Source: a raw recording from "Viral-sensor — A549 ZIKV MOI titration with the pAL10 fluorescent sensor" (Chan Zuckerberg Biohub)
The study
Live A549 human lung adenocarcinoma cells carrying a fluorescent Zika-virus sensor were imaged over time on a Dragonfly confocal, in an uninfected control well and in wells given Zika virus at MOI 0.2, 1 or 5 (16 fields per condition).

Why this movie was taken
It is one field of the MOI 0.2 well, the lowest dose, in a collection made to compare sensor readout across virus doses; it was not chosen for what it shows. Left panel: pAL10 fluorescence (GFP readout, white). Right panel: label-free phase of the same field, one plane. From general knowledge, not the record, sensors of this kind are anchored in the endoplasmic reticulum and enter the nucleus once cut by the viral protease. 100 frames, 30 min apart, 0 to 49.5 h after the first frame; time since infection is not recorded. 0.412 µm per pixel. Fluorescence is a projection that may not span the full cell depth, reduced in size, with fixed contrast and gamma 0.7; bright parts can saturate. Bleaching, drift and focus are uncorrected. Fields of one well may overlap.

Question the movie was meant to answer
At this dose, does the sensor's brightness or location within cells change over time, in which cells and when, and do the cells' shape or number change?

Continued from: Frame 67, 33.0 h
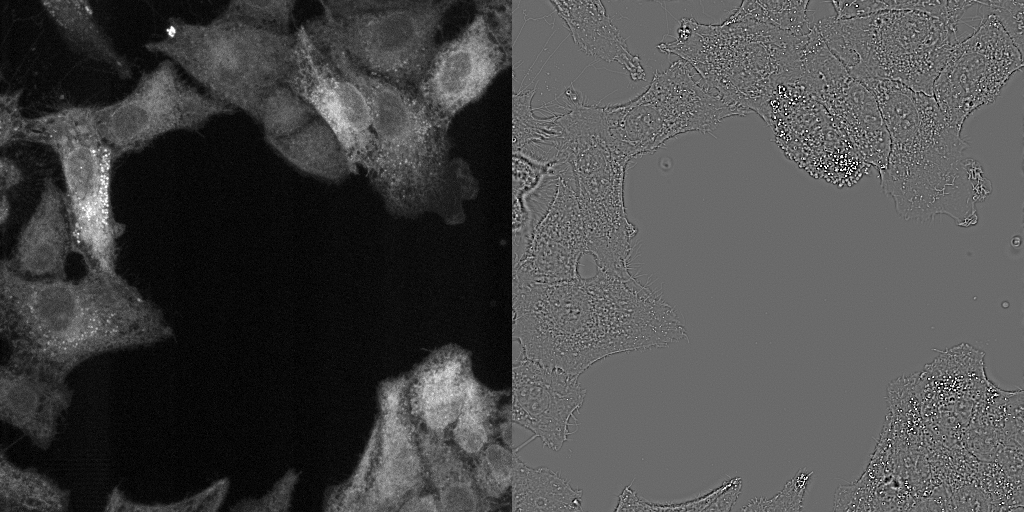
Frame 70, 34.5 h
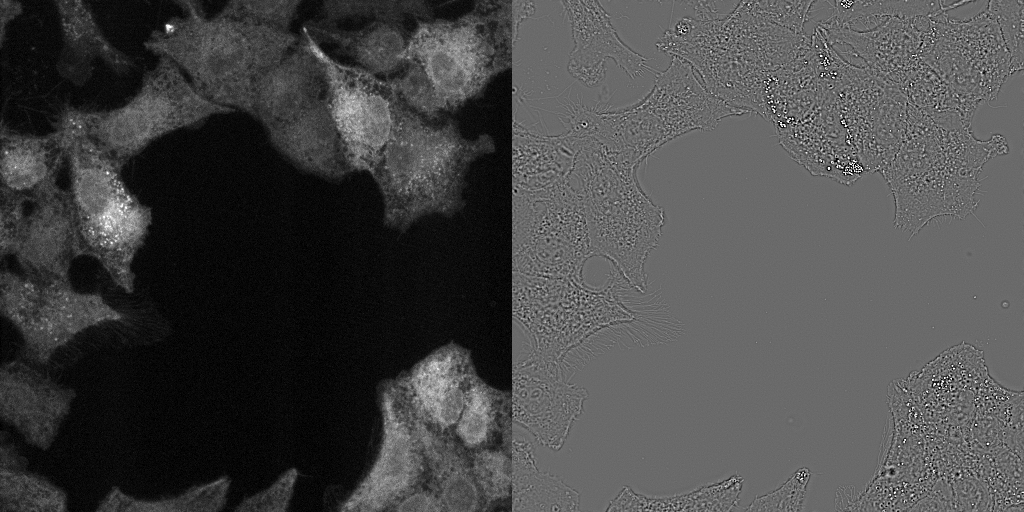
The granular cell and lower crawling cell lose their broad contact after about 5 h. The granular cell's lower end pulls away by 33.5 h, then its body shortens and bulges into the open space, carrying punctate ER with it. The crawling cell still holds its pointed front at 34.0 h, with a plainly dark nucleus, but withdraws by 34.5 h, leaving a fan of retraction fibres, and its nucleus can no longer be made out. Retraction over fibres together with loss of the nuclear outline fits early mitotic rounding, when the envelope breaks down; thickening during a migratory contraction is the alternative. Either explains the lost contrast better than cleavage.

A dim cell at the upper right divides: it pulls in by 33.5 h, forms two refractile bodies at 34.0 h and is flattening as probable daughters by 34.5 h. Two compact cells at the left edge at 34.0 h favour mitosis there too. The right-flank cell swaps one short-lived lamella for another. The lower-right bright nuclei show no clear further gain; I see no death.

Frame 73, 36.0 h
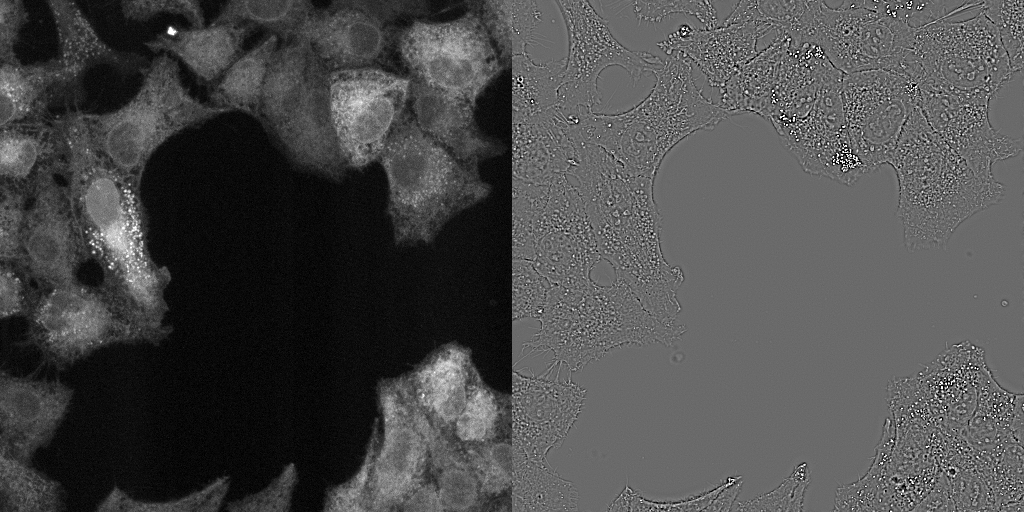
The granular cell now gives the strongest candidate so far for sensor release. Its nucleus, roughly level with nearby cytoplasm at 34.5 h, becomes a smooth, evenly bright oval by 36.0 h, brighter than the cytoplasm around its upper side though not the dense perinuclear mass. NS2B-NS3 cleavage could send GFP there. Sharper focus may contribute, but the neighbouring bridge cell's nucleus is dark and rimmed in the same frame. Cytoplasmic loss is not evident, so the nuclear gain must persist to count. Meanwhile the cell extends a blunt process downward at 35.0 h that broadens into a ruffled front.

The crawling cell goes on into division: by 35.0 h it is a refractile ball giving little fluorescence above a wide bed of retraction fibres, and by 36.0 h two punctate cells, probably daughters, occupy its area. The island's upper-left cell also rounds at 35.0 h, forms two daughters by 35.5 h and flattens by 36.0 h. The bright right-island cell withdraws its tapered tail. I see no death.

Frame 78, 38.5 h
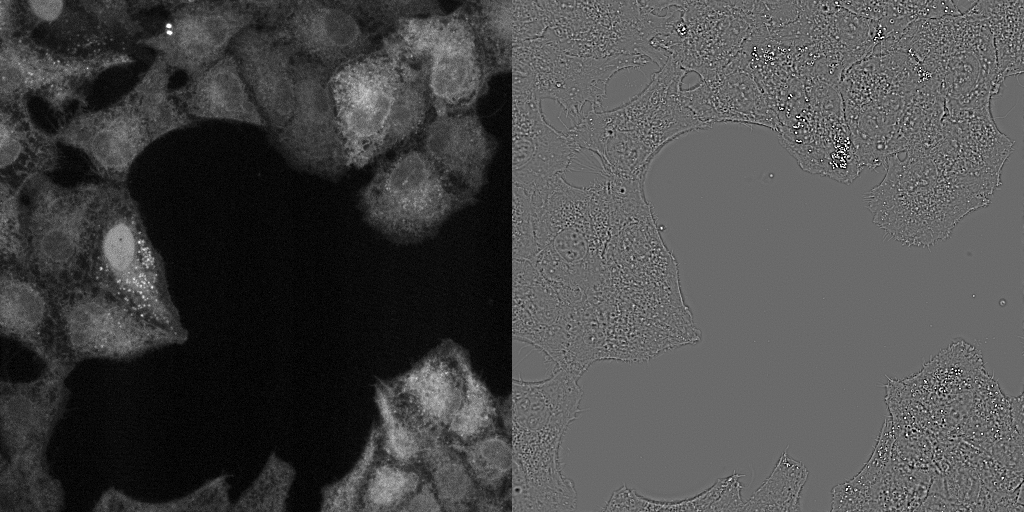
The granular cell is now convincingly releasing its sensor, the first in this field to be seen doing so. Its nucleus stays a smooth oval from 36.0 to 38.5 h, broken only by a small dark spot, probably a nucleolus, and keeps brightening to nearly twice its level of 29–32 h. The dense perinuclear ER signal beside it fades stepwise, leaving mainly puncta in a dim cytoplasm. Lasting nuclear gain with cytoplasmic loss fits NS2B-NS3 cutting pAL10 and GFP entering the nucleus. Flattening might dim the ER, but the neighbours' nuclei remain rimmed and no brighter than their cytoplasm. The puncta persist, so some GFP may be held in vesicles or aggregates. The cell stays spread and attached.

A similar bright nucleus enters at the upper-left edge by 37.5–38.0 h, behind a dim, punctate process that had been extending in for hours. Its conversion happened out of view.

Two cells divide. In the lower-right group, one rounds at 37.0 h around a dark centre, probably chromosomes excluding sensor, and leaves two compact daughters by 37.5–38.0 h. The right-flank cell rounds at 36.5 h above a fan of retraction fibres, with a dark bar across its middle like a metaphase plate. By 37.0 h one daughter spreads back along the fibres and another lies against the bright island cell, its nucleus no brighter than its cytoplasm by 39.0 h. I see no death.

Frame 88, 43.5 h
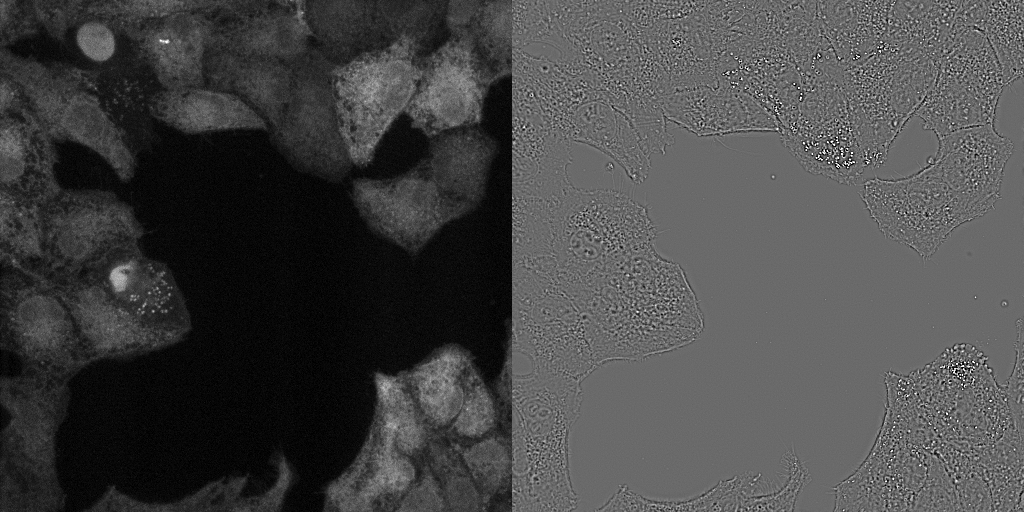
The granular cell, now the firmest case of sensor release, is probably moving into later infection: its GFP-filled nucleus is shrinking. Between 39.0 and 42.0 h the nucleus brightens while its area falls from roughly 210 to 125 µm², and by 43.0 h it is compact and angular. It looks indented at 42.5 h and crescent-like at 43.5 h, cupped against a dim area, but is filled out at 43.0 h; such a reversal fits alternating focus through a small, uneven nucleus better than a lasting indentation. Its summed GFP does not rise as it shrinks, so the added brightness is concentration rather than more cleavage. In other Zika-infected A549 cells, replication membranes cluster on one side of the nucleus as infection proceeds (PMC13288479) and could press on it; early chromatin condensation before death is an alternative. The cytoplasm stays dim with fewer, dispersed puncta, and the cell remains attached.

The second converted cell enters fully, with a smooth, bright nucleus and very dim cytoplasm. A thin, punctate sheet, probably its own, reaches the open space where the bridge cell has parted from the island by 42.0 h. The bridge cell's nucleus remains dark and rimmed, so nearby sensor is still uncut. I see no completed division or death.

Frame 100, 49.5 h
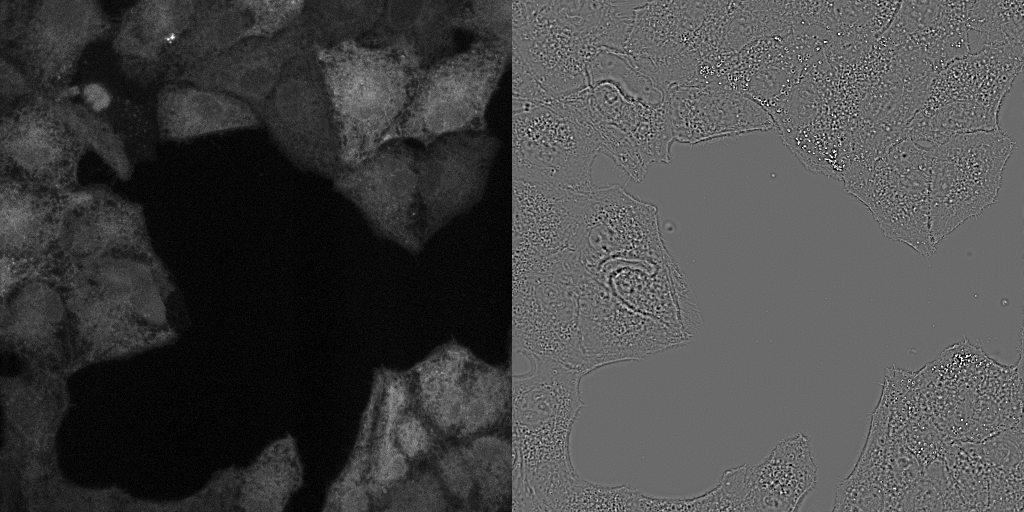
Both converted cells are now failing, the granular cell first. Its nucleus stays bright to 49.0 h but keeps contracting, to about 85 µm², and its side facing the puncta flattens from about 46 h. In phase, ring-like refractile edges build around the nucleus from about 45 h, and a clear, granule-free pocket opens beside it by 46–47 h. So slow a course fits a swelling compartment or a cell rounding up better than rapid apoptotic collapse; in other Zika-infected cells, ER-derived vacuoles precede a paraptosis-like death (PMC6971992), but nothing here identifies the pocket. Between 49.0 and 49.5 h nuclear GFP and puncta both vanish and the outer margin withdraws, leaving fine fibres, while a raised, refractile body remains and neighbouring cytoplasm appears at its site. Membrane rupture would release soluble GFP, but losing the puncta too also suggests that the cell lifted above the imaged depth. Death is likely, not proven.

The second converted nucleus is notched by 44.0–45.0 h and halves in area between 43.0 and 49.0 h as a similar clear pocket with a curved refractile edge grows beside it from about 46 h, probably the same course. Most well-resolved neighbouring nuclei remain outlined and no brighter than their cytoplasm, so no spread is evident. Unconverted cells still round: one at the lower edge at 44.0 h and a dim lower-right cell at 49.0 h, probably mitoses. At the right, the gap between cells has narrowed to a sliver by 49.5 h.

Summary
These A549 cells carry pAL10, a sensor probably held in the ER until Zika's NS2B-NS3 protease cuts it and GFP can enter the nucleus. For the first 34 h the cells mainly migrate and divide, filling part of the open space, while well-resolved nuclei stay dark inside sensor-rich rims. Divisions recur (about 1, 5, 17, 21, 25–26, 32 and 34–38 h), and resolved daughters regain rimmed nuclei no brighter than their cytoplasm, so the sensor probably returns uncut to the ER.

The granular cell at the left then changes. Its nucleus becomes smooth and bright by 36.0 h, and its dense perinuclear signal fades by 38.5 h, as expected from cleavage. A second cell, already converted, enters at the upper left by 38.0 h. Both nuclei later shrink to about half their area or less and lose their oval outline, while clear pockets and refractile edges develop beside them from about 45–46 h. The first cell's GFP is present at 49.0 h and gone at 49.5 h, leaving a refractile body; the second nucleus remains, small and bright, at 49.5 h. Death is probable in the first but unproven.

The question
Partly answered. Sensor location changes convincingly in one cell followed throughout conversion (34.5–38.5 h), and a second enters already converted. Brightness also varies with rounding, thickness and focus, which alternates between successive frames late in this movie, so transient nuclear contrast loss (6.5–11.0 h, 20.0 h) or a crescent seen only in every other frame (42.5–43.5 h) is not biological evidence. Most resolved neighbours stay uncut to 49.5 h; crowded lower-right nuclei remain ambiguous. Shape changes in converted cells are nuclear shrinkage and flattening (39.0–49.0 h) and a final refractile body. Cell number rises clearly between 0.0 and 49.5 h through division and immigration. In frames sampled from two uninfected fields and another MOI 0.2 field no comparably bright, converted nucleus appears, whereas a sampled MOI 1 field has several by 24.5 h. This fits infection-driven release, but so few fields, no viral marker and an unknown infection time cannot establish dose dependence or prove infection.

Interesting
1. The converted nucleus shrinks from about 210 to 125 µm² within 3 h of 39.0 h while its GFP concentrates, and a clear pocket opens beside it hours later. A remodelled ER compartment or vacuole may press on it, though condensation before death is possible. High confidence in the shrinkage, low in its cause. Test: image DNA, ER and vimentin live, then stain for NS3, double-stranded RNA and cleaved caspase-3.

2. The granular cell held dense pAL10 puncta by 25.5 h, well before conversion, and some outlasted the perinuclear loss. Uninfected cells with similar puncta and dark nuclei show that puncta alone do not mark infection. They could be ER aggregates, lysosomes or sensor that the protease cannot reach. High confidence in the puncta, low in their identity. Test: lysosome and ER markers and a cleavage-resistant sensor.

3. Neighbours stayed largely uncut for over 10 h beside converted cells. Spread may be slow, blocked by interferon, or not yet detectable. Moderate confidence in the observation, low in its explanation. Test: longer imaging with JAK inhibition or neutralising antibody, then viral RNA staining.

